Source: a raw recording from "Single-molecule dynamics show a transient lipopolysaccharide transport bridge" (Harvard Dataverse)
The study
The authors use single-molecule TIRF microscopy of bacteria (inferred to be live Escherichia coli) with one dye-labelled subunit (LptA, B, C, D or E) of the machine that carries lipopolysaccharide (LPS) from the inner to the outer membrane. Some recordings are made for tracking, others for spot lifetimes.

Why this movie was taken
It is one of many lifetime recordings, here of untreated cells. Grey spots are labelled LptC, the inner-membrane-anchored subunit; tag and dye are unknown. Cell outlines are not shown, and only the side of each cell next to the coverslip is lit. Exposures last 500 ms with dark gaps between them: 150 frames, unevenly spaced (mean 1.24 s, range 1.04-2.51 s), 0 to 185.4 s, the start of a 188-frame, 239 s recording. No stimulus is recorded. The view is a spot-rich 30.7 µm crop enlarged 2x (0.080 µm per pixel), lightly smoothed, with a static background subtracted and fixed contrast; the brightest objects saturate. Bleaching and drift are not corrected. Spots are diffraction-limited and may vanish by bleaching, blinking or leaving the lit zone; some may be dye on the glass.

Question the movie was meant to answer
How long do individual LptC spots stay visible in one place in untreated cells?

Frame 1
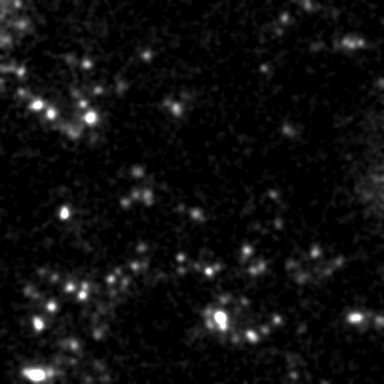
Lipopolysaccharide (LPS) is made at the inner membrane but has to reach the cell surface, and the Lpt machine carries it there. From other work, the ATPase LptB powers LptF and LptG, which extract LPS from the inner membrane. LptC, anchored beside them by a single helix, passes it to a periplasmic bridge of LptA, and LptD-LptE inserts it into the outer leaflet of the outer membrane. An LptC outside a bridge should diffuse in the inner membrane. One joined through LptA to LptD should be held in place, because outer-membrane proteins hardly move and LptD sits in scattered islands (PMC11912417). Each 500 ms exposure smears fast molecules, so compact spots favour slow or held LptC, and their persistence may report how long a bridge lasts, cut short by bleaching or blinking.

At this first moment labelled LptC appears as dozens of compact spots gathered in groups and rows several micrometres long, probably following unseen cells. Compactness in one exposure means slow over half a second, not bound. Faint haze among some groups may be mobile LptC, out-of-focus molecules or autofluorescence. Most spots are dim enough to be one or a few dyes, while the few saturated, elongated objects are probably several unresolved molecules, aggregates or dye on the glass. One frame cannot separate bridged LptC from otherwise slowed LptC, or give any lifetime.

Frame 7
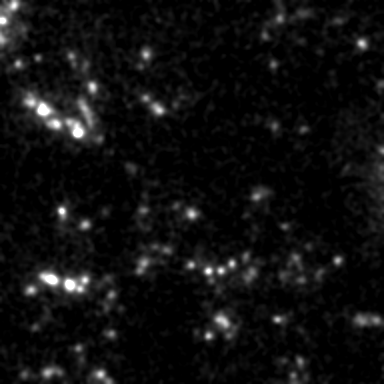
Most labelled LptC is now exchanging positions within its cells rather than staying in place. The same groups and rows persist over 7 s, but the spots inside them rearrange between almost every pair of exposures about a second apart. This fits inner-membrane LptC diffusing and perhaps pausing briefly, although crowding prevents identities from being followed. Bleaching alone cannot explain it, because signal also returns: the small isolated left-hand group fades by 4-5 s, then shows about three spots at 6 s.

Several saturated objects are not stable aggregates, since the lower-left one resolves into separate spots within about 2 s, probably chance overlap of several LptC molecules.

A minority stays put in every frame: a lone upper spot, left of centre, a bright spot in the central row, and one standing by itself to the right of the lower-centre group. Each could be bridged LptC or dye on the glass. Long-lived LptC bridges therefore look uncommon so far.

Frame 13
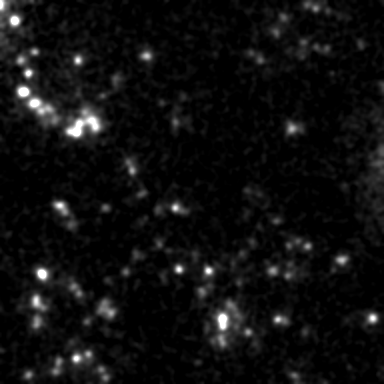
LptC now appears as two overlapping behaviours: most molecules keep moving, while a few stay put for seconds. Within the central row, one spot holds its place to 15 s, as it has since the start, while its neighbours are replaced. The spot right of the lower-centre group does the same, as does the lone upper one. Just above that row, one of a close pair stays put until 14 s and has nearly gone at 15 s; its partner brightens at 9 s and remains. An upper-right spot dims at 11 s and is essentially lost by 14 s. These endings could be bridge release, bleaching or blinking.

Mobile LptC still dominates. The bright lower-left spots give way to a dim band at 9 s, then re-form compact spots, and the lower-right signal alternates between streak and spot, as expected if molecules move along a cell during an exposure. The isolated left group fades, then returns.

The held molecules are bridge candidates, though dye on the glass or repeated visits to one site remain possible.

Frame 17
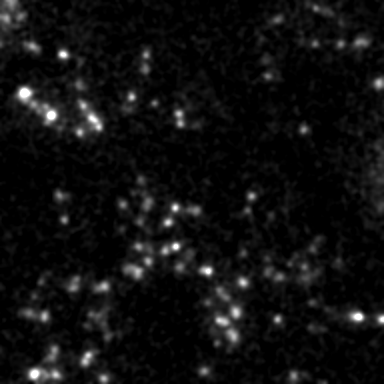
The slow LptC population is outlasting the mobile one: the candidates still present at 15 s, including the central-row spot and the one right of the lower-centre group, are still visible in place at 20 s. Both have been in every exposure since the start, so they have persisted for at least about 20 s, with their endings unseen. That suits LptC tethered through a bridge, though none is proven bridged. The lone upper spot also persists, dimmer at 19-20 s, while a second spot appears beside it.

Other LptC seems only to pause. Up and right of the central-row spot, a bright spot holds for 16-17 s and is lost by 19 s, by release, bleaching or blinking. The left group almost empties at 17 s and partly refills by 20 s, probably as LptC diffuses around the cell's curved side and out of the lit zone. In the upper-left row, beads reshuffle each exposure while its outer end stays bright, from one held molecule or repeated visits, perhaps to a pole.

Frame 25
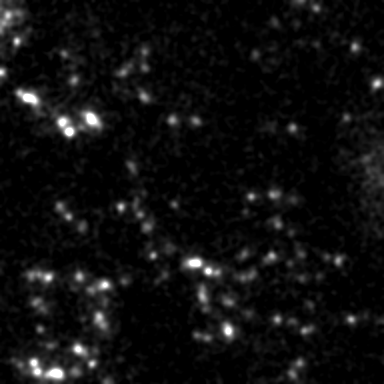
Slow LptC keeps outlasting its mobile neighbours. The central-row spot and the one right of the lower-centre group hold their places in every exposure, so both have now lasted at least about 30 s with no ending seen. A third spot, right of centre and above that row, stays from about 19 s to 30 s. Tethering through an LptA bridge could explain this, but so could dye on the glass, most of all for the spot right of the lower-centre group, which has little moving LptC around it.

Elsewhere LptC is only briefly concentrated. In the left-hand lower row, a saturated patch forms at 24 s, persists to 26 s, then gives way to a smeared band at 29 s and separate spots at 30 s. That suits several mobile molecules overlapping and dispersing better than bleaching or a stable aggregate.

The lone upper spot, in place since the start, blurs at 21 s and is essentially absent at 24-25 s, an ending after about 23 s. The weak signal that returns may be blinking or new visitors. The upper-left row's outer end dims by 29 s as brightness shifts to a neighbouring group, so repeated visits now seem likelier there than one held molecule.

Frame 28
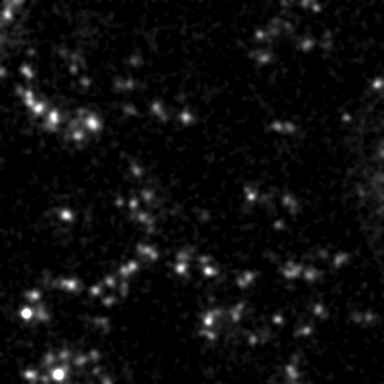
LptC still falls into a mobile majority and a held minority, and the gap between their timescales is widening. The central-row spot and the one right of the lower-centre group stay in place through every exposure, so each has now lasted at least about 34 s; the third, above that row, has reached about 15 s. Two spots near the right edge also hold, the lower since about 22 s and the upper since 26 s. If these carry the same dye as the rest, bleaching usually takes tens of seconds, so it is a poor explanation for signals lost within a second or two. Bridging remains plausible for those inside LptC-filled cells. The lower right-edge spot has no mobile LptC around it, so it is more likely dye on the glass.

Right beside the held central-row spot, the saturated patch splits at 31 s, is only haze at 32 s, and is replaced by a spot in a slightly different place at 34 s. Neighbouring LptC therefore probably diffuses freely past a held molecule. In the upper-left row, signal fades to dim beads at 31 s, then brightens again, which favours redistribution over bleaching.

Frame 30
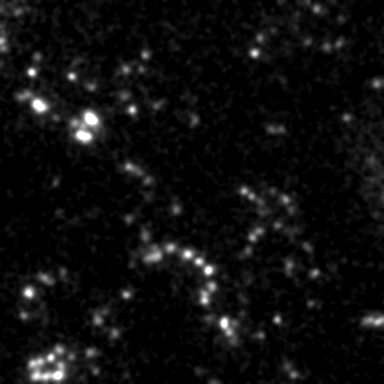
Mobile LptC redistributes again within about two seconds, while the held minority stays put. The central-row spot and the one right of the lower-centre group keep their positions in every exposure, now for at least about 36 s. The two right-edge spots also hold, though dimmer, which could be partial blinking or a shift in focus.

Around the held central-row spot, the beads on the row's left side thin out by 35 s, and by 36 s separate spots trace an arc through the held one. This probably mixes a few molecules arriving with others slowing, so the arc should not be read as a lasting assembly. In the bottom-left cells, saturated signal opens into a ring of several spots, again suggesting overlapping LptC molecules rather than one aggregate.

The isolated left spot reappears about 2 µm away at 35 s and is almost gone at 36 s. One molecule could have travelled that far and then paused, but a different LptC entering the lit zone is equally possible.

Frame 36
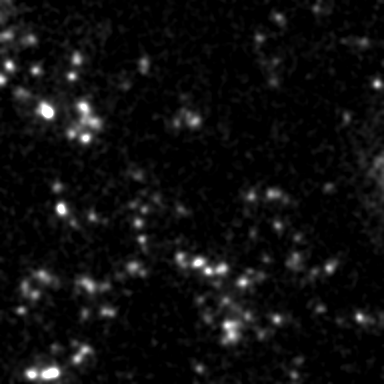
Mobile LptC keeps reshuffling while the held minority endures. The central-row spot and the one right of the lower-centre group remain in place through every exposure, now for at least about 44 s, as the arc around the former dissolves by 37 s. The third spot, above the row, also persists, after about 25 s. The upper right-edge spot stays and is bright again at 44 s, so its earlier dimming was not permanent bleaching or release.

In the upper-left row, the inner group falls from saturated spots to haze by 37 s, brightens at 40 s and shows several separate spots by 44 s, as expected from mobile LptC scattering and regathering. The left group, nearly empty at 41 s, regains a bright spot by 44 s, probably by entry into the lit zone.

Between these extremes, a spot right of the inner group holds from 36 to 39 s, then gives way to smeared signal nearby at 40 s. This could be a transient interaction ending, although blinking plus a passing molecule would look similar.

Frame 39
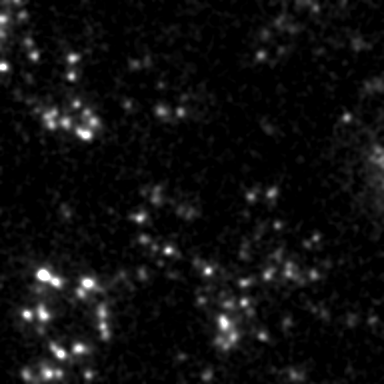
The clearest separation yet between held and mobile LptC comes as the central row empties around its held spot. Four or five bright spots at 44 s become a string of beads at 45 s. By 47 s the held one at the row's right end stands almost alone, unmoved, now at least about 47 s old. One other bright spot lies over 3 µm away at the row's left, at a place empty three seconds earlier. Bleaching alone would not clear the neighbours while sparing the held spot, so they probably diffused away. The spot further above the row also holds through all four exposures.

Two bridge candidates appear to end. The spot right of the lower-centre group, steady since the start, is lost between 44 and 45 s, in a single exposure and without dimming first, as one dye would vanish. The upper right-edge spot, bright at 44 s, dims over 45-46 s and leaves only haze at 47 s, after roughly 20 s. Release, bleaching, blinking or defocus could explain either.

Meanwhile the isolated left spot is lost within about a second, while the left-hand lower row goes from smeared signal to saturated spots by 47 s, probably mobile LptC converging by chance. The upper-left inner cluster breaks into several separate spots.

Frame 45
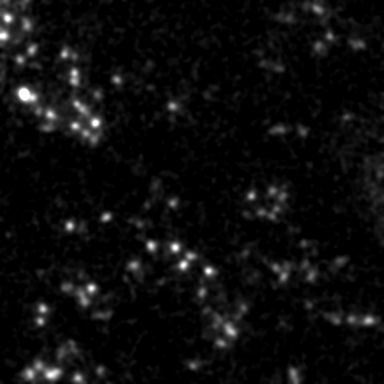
One LptC signal in the central row stays held while a newcomer only pauses there. The spot at the row's right end keeps its place in every exposure, now for at least about 55 s. The bright spot that appeared at the row's left by 47 s lasts about two exposures; by 50 s the brightest signal lies about 0.6 µm away, and by 51-52 s the first site has dimmed. That order fits a mobile LptC pausing for a second or two and diffusing off, although bleaching plus an arriving neighbour would look the same. The third spot, further above, also stays, even as mobile LptC fills a ring beside it.

The upper right-edge spot, nearly lost at 47 s, is bright again at its site by 50-51 s and gone at 52 s. A loss of a few seconds is therefore not proof of release.

The saturated lower-left spot creeps along over 47-52 s, then gives way to weaker spots, probably a slow group dispersing, with some bleaching possible. In the lower-right cell, a dim line brightens into a row by 55 s, so mobile LptC is again entering the lit zone.

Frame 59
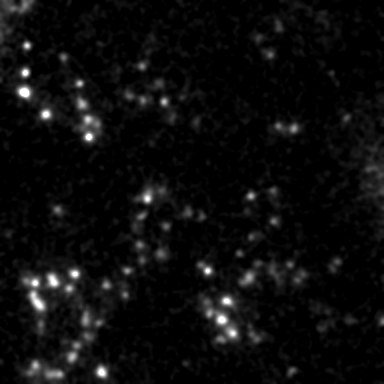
Some LptC sites stay occupied for tens of seconds while mobile LptC remixes around them. The spot at the central row's right end keeps its place, now for at least about 72 s. The third one, further above, also persists, though faint at 57 s, for about 53 s so far as most of the ring beside it scatters. The upper-left row's outer spot holds for about 17 s while the neighbouring beads rearrange. The same end was bright at 18-26 s and mostly empty in between, so this site is revisited as well as held. LptA bridging, repeated occupancy or dye on the glass would each fit.

New holding begins too. A spot above the inner end of the upper-left row appears abruptly at 59 s and stays, another between the left-hand lower group and the central row stays from about 56 s, and one beyond the upper-left row's outer end from about 67 s.

Most other LptC moves freely. Of four bright central-row spots at 55 s all but the held one have dispersed by 57 s, and a bright spot to their right appears only at 61 s. The left-hand lower group gathers into saturated spots at 61-66 s, weakens at 70 s and brightens again by 72 s, so recirculation explains its changes better than progressive bleaching.

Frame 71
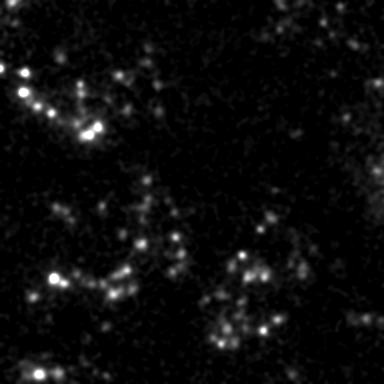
LptC keeps being held for seconds amid mobile neighbours, and both arrivals and endings appear. Two adjacent spots at the outer end of the upper-left row hold their places in every frame for 15 s, while the beads leading inward from them rearrange each time. In the left-hand lower group, another spot stays fixed from 72 to 85 s and is nearly gone at 87 s, beside saturated signal that shifts and changes shape. The spot at the central row's right end, in place since the start, dims at 82 s and is gone by 86 s, after more than 80 s. The one further above it ends at about 73 s, after about 54 s. Release from a bridge, bleaching or blinking could each end these signals.

Right of the lower-centre group, one spot appears at 76-77 s and a neighbour by 82 s, and both remain at 87 s. The neighbour may be mobile LptC newly captured, perhaps by LptA. The first is a return: it lights up within about 10 nm of where an equally bright spot was lost at 45 s. That suits one fixed dye recovering from a long dark state, possibly on the glass, better than a fresh capture. Elsewhere, an arc of spots at 75-77 s has broken up by 82 s, as expected from diffusion.

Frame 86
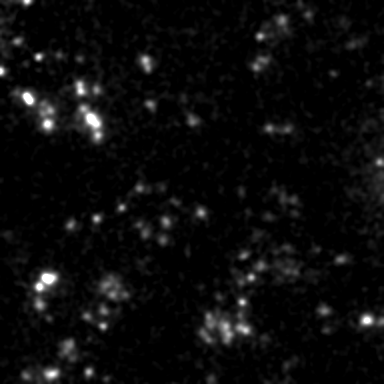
Several held LptC signals now end, and one of them has a visible beginning inside LptC-filled surroundings. Of the two spots right of the lower-centre group, the lower, first held at about 81 s, is nearly lost by 93 s, so it lasted about 10 s, as expected if mobile LptC joins a bridge and later leaves. The upper goes by 100 s, again in one exposure. Because it had already come back at the same place and brightness, it more likely reports a blinking dye than capture and release.

In the upper-left row, one outer spot keeps its place to 102 s and is gone at 106 s, after about 35 s. Its neighbour dims at 97 s and lies about half a micrometre away by 106 s, so it may not have been one continuously held molecule. The spot between the left-hand lower group and the central row ends at about 103 s, after about 47 s. Above the lower-centre group, another spot holds from 87 to 102 s and then dims, while a new one below it stays from 100 to 106 s. Right of the left-hand lower group, a further spot appears at about 90 s and stays.

The left-hand lower group almost empties by 93 s and has bright spots again at 97 s, so mobile LptC still redistributes rather than simply bleaching away.

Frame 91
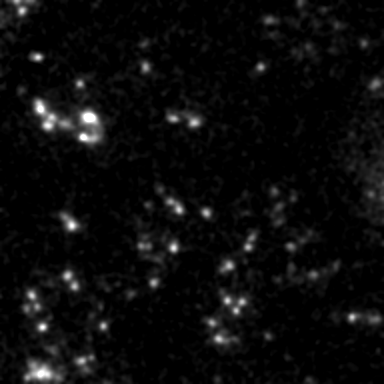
Held and mobile LptC still coexist within the same groups, and the held molecules are clearest where their neighbours clear away. Below and right of the left-hand lower group, one spot keeps its place in every exposure from 106 to 112 s, as it has since about 90 s. A second appears further left at 109 s and stays for the three exposures left, too short to call a capture. The spot above the lower-centre group that appeared at 100 s also persists, now for about 12 s, while a spot above it lasts to 108-109 s and is lost by 111 s. Two spots beside the upper-left row hold throughout, one of them in place since 59 s, now for over 50 s.

Mobile LptC redistributes in seconds: the saturated left-hand lower signal opens into a string of spots at 107 s, mostly vanishes by 108-109 s, and several spots return at 111 s. In the lower-right cell a saturated spot fades, streaks, then gives way to two.

The signal in the lone upper cell fades by 108 s and returns at 112 s, but it lies more than half a micrometre from the site held in the first 20 s. Mobile LptC visiting that cell's lit side explains it better than rebinding at the old site.

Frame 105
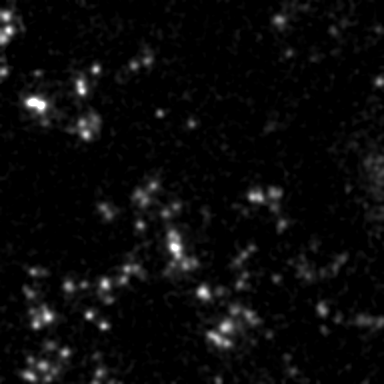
LptC still splits into a mobile majority and a held minority, and this interval adds another probable capture. Left of the central row, where signal is smeared at 114 s, a compact spot appears at 116 s and keeps its place in every frame to 129 s while beads around it rearrange. Mobile LptC being caught, perhaps by LptA, would look like this, and here it happens inside a cell full of moving LptC. The spot right of the left-hand lower group holds throughout, now for about 39 s, whereas another below that group is gone by 114 s. In the upper centre, a dim spot stays fixed from 112 to 129 s. It looks brighter for a few exposures around 118 s because signal just beside it overlaps, probably a passing LptC. The spot above the lower-centre group, first seen at 100 s, persists to 118 s and is lost by 121 s, after about 20 s, by release, bleaching or blinking.

Below the central row, one site is bright at 112 s and again at 129 s, but LptC signal sits elsewhere in between, so return to a site is not retention. The upper-left inner group falls from saturated spots to haze by 123 s and partly refills by 129 s, again favouring redistribution.

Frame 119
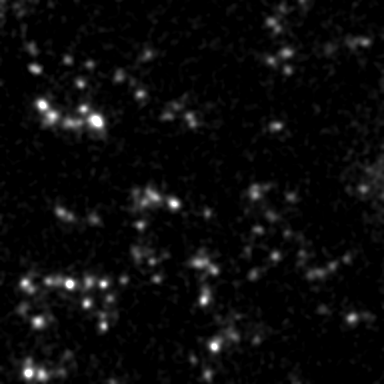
Held LptC stays put while mobile LptC leaves and re-enters view around it. Three candidate sites keep their spots in every exposure: one below the central cluster, in place since 116 s, one right of the left-hand lower group, since about 90 s, and the dim isolated one in the upper centre, since at least 112 s. They have been occupied for about 31, 57 and 35 s. Tethering through LptA would explain this, and the first two lie within signal from moving LptC. Replacement in the short dark gaps or dye on the glass could too.

The left group shows the mobile population best: it goes from one bright spot at 132 s to three in a line at 138 s, is nearly empty at 141-144 s, and holds dim spots again by 147 s. Probably LptC is circulating around the cell and in and out of the lit zone. The left-hand lower row similarly fills by 147 s after being sparse at 144 s.

Right of the upper centre, a spot appears at 141 s, is missing at 142 s, and then stays from 143 to 147 s. A lone cell with mobile LptC lies there, so this may be a pause or a possible new capture.

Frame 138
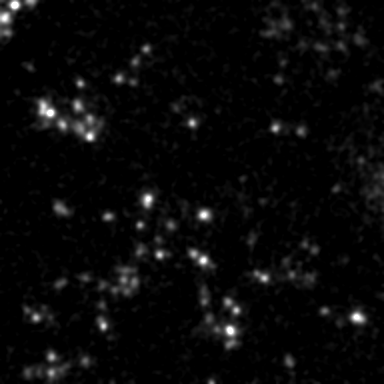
A few LptC sites stay occupied while the mobile majority turns over around them, and one site becomes visible as its neighbours leave. In the central row, a spot is present in every exposure from about 148 to 170 s, standing apart from 159 s once the surrounding LptC has scattered. The one below it holds for all 23 s, now for about 54 s since 116 s. The site right of the left-hand lower group has been occupied for about 80 s. The upper-centre one, about 58 s old or more, becomes nearly twice as bright from about 164 s without moving, by a second LptC or a shift toward the glass. Such durations suit tethering through LptA. Only gaps of about a second leave room for replacement, but dye on the glass remains possible.

Mobile LptC empties the saturated left-hand lower row at 151 s, yet refills it at 152 s and again at 164-165 s. Its average signal since 148 s is under half that at the start, so bleaching or net loss from the lit zone acts slowly beneath rapid exchange.

The possible new capture right of the upper centre now looks doubtful: its site is empty at 154-159 s, while signal lies about half a micrometre along the same cell at 158 s, and it returns by 170 s. Mobile LptC in that cell would produce this.

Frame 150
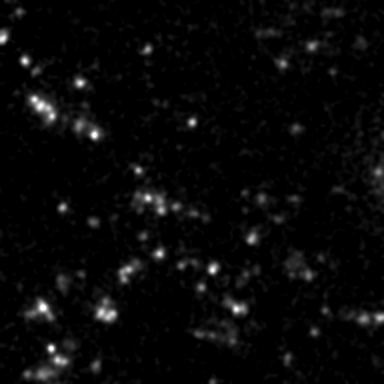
Two of the longest-held LptC signals end here, while others last to the end of the sequence and most LptC remains mobile. The spot below the central-row site fades out at about 176 s, after about 60 s. The one right of the left-hand lower group vanishes between 176 and 178 s in one exposure, after about 86 s. Both had begun inside cells full of moving LptC, so they are the best candidates for long tethering through LptA that then ended, by release or by bleaching. Single-exposure loss without a prior decline is what one dye would give in either case.

The isolated upper-centre spot keeps its place and is still visible after at least about 73 s, and the spot beside the upper-left row after about 126 s, so these are lower limits. The central-row site stays occupied too, about 37 s since 148 s, but it has changing neighbours, so replacement is more likely there. A stubborn dye on the glass could look the same as any of these.

Mobile LptC dominates elsewhere. The bright spot toward the central row's right end is gone by 173 s, and the saturated lower-centre signal scatters by 175 s, forms a ring of spots at 183 s and becomes a dim band at 185 s. Left of it, LptC almost clears at 178 s, then regathers into a saturated cluster by 185 s. Such recovery means bleaching has not exhausted the labelled pool, though it still shortens individual lifetimes.

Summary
LptC sits in the inner membrane beside LPS-extracting LptB-F-G. From other work, it joins an LptA bridge to LptD-LptE in the outer membrane, whose proteins are nearly immobile (PMC11912417), so bridged LptC should stay put while free LptC diffuses. Throughout the movie, LptC showed a mobile majority and a held minority. Mobile LptC reshuffled between exposures about a second apart and, over the whole recording, filled rod-shaped cells. Saturated patches formed and dispersed (24-30 s), groups emptied and refilled (left group, 132-147 s), and clusters regathered as late as 185 s, so redistribution, not bleaching alone, drove these changes. Total signal in cells fell by only about a third. Held LptC kept its place for seconds to more than a minute while neighbours turned over, most clearly at 44-47 s. The spot at the central row's right end was one site, occupied in almost every exposure from 0 to about 82 s. The best candidates for capture and loss inside cells are spots seen at 116-176 s below the central cluster and at 90-177 s right of the left-hand lower group. The spot right of the lower-centre group is not a clean capture: it was present at 0-44 s, dark for about 32 s, and back within about 10 nm at 77-98 s.

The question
Partly. About three quarters of the brighter LptC spots had no spot within 0.15 µm one exposure later. About 15% still did after 6 s and 10% after 19 s, with chance coincidence at roughly 3-5%. Linking spots by position gave 26 that stayed 20 s or more, against 6 when the frames were shuffled, and a second recording from the same day looked the same (26 against 9). Held spots with both ends seen lasted about 10 s (81-91 s), 20 s (100-120 s), 35 s (68-103 s), 60 s (116-176 s) and 86 s (90-177 s). Sites still occupied at 185 s had lasted at least about 73 s (upper centre) and 126 s (beside the upper-left row). These are apparent lifetimes. Several losses occurred in a single exposure, which release and bleaching share, and blinking can split one stay into two. Some may not be in cells: in a sister recording with cell outlines, several spots held over 10 s lay 0.7-2 µm outside any cell. A bridge lifetime needs spots restricted to cells, many more of them, and a bleaching correction.

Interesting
First, a spot can disappear for half a minute and return at the same place and brightness (right of the lower-centre group, dark at 45-76 s). Little mobile LptC surrounds it, so a dye in a long dark state, perhaps on the glass, is likelier than a reused bridge site. Confidence is moderate. Recording the same dye on bare glass, and allowing long gaps when measuring lifetimes, would test it.

Second, held spots at 116-176 s and 90-177 s began in mid-recording among mobile LptC, which suggests that bridges may form and dissolve during normal growth. Confidence is moderate that molecules arrived and stopped, low that they were bridged, because an isolated spot near the right edge with no cell-like signal also appeared in mid-recording (22 s) and lasted about 70 s. Depleting LptA or LptD should remove true captures but not these, and varying the dark interval would separate release from bleaching.

Third, the upper-centre spot became nearly twice as bright at about 164 s without moving. A second LptC may have been held within one diffraction-limited spot, as clustered LptD (PMC11912417) would allow. Confidence is low, since a shift in focus or toward the glass could do the same. Counting brightness steps with sparser labelling, alongside two-colour imaging with LptD, would test it.

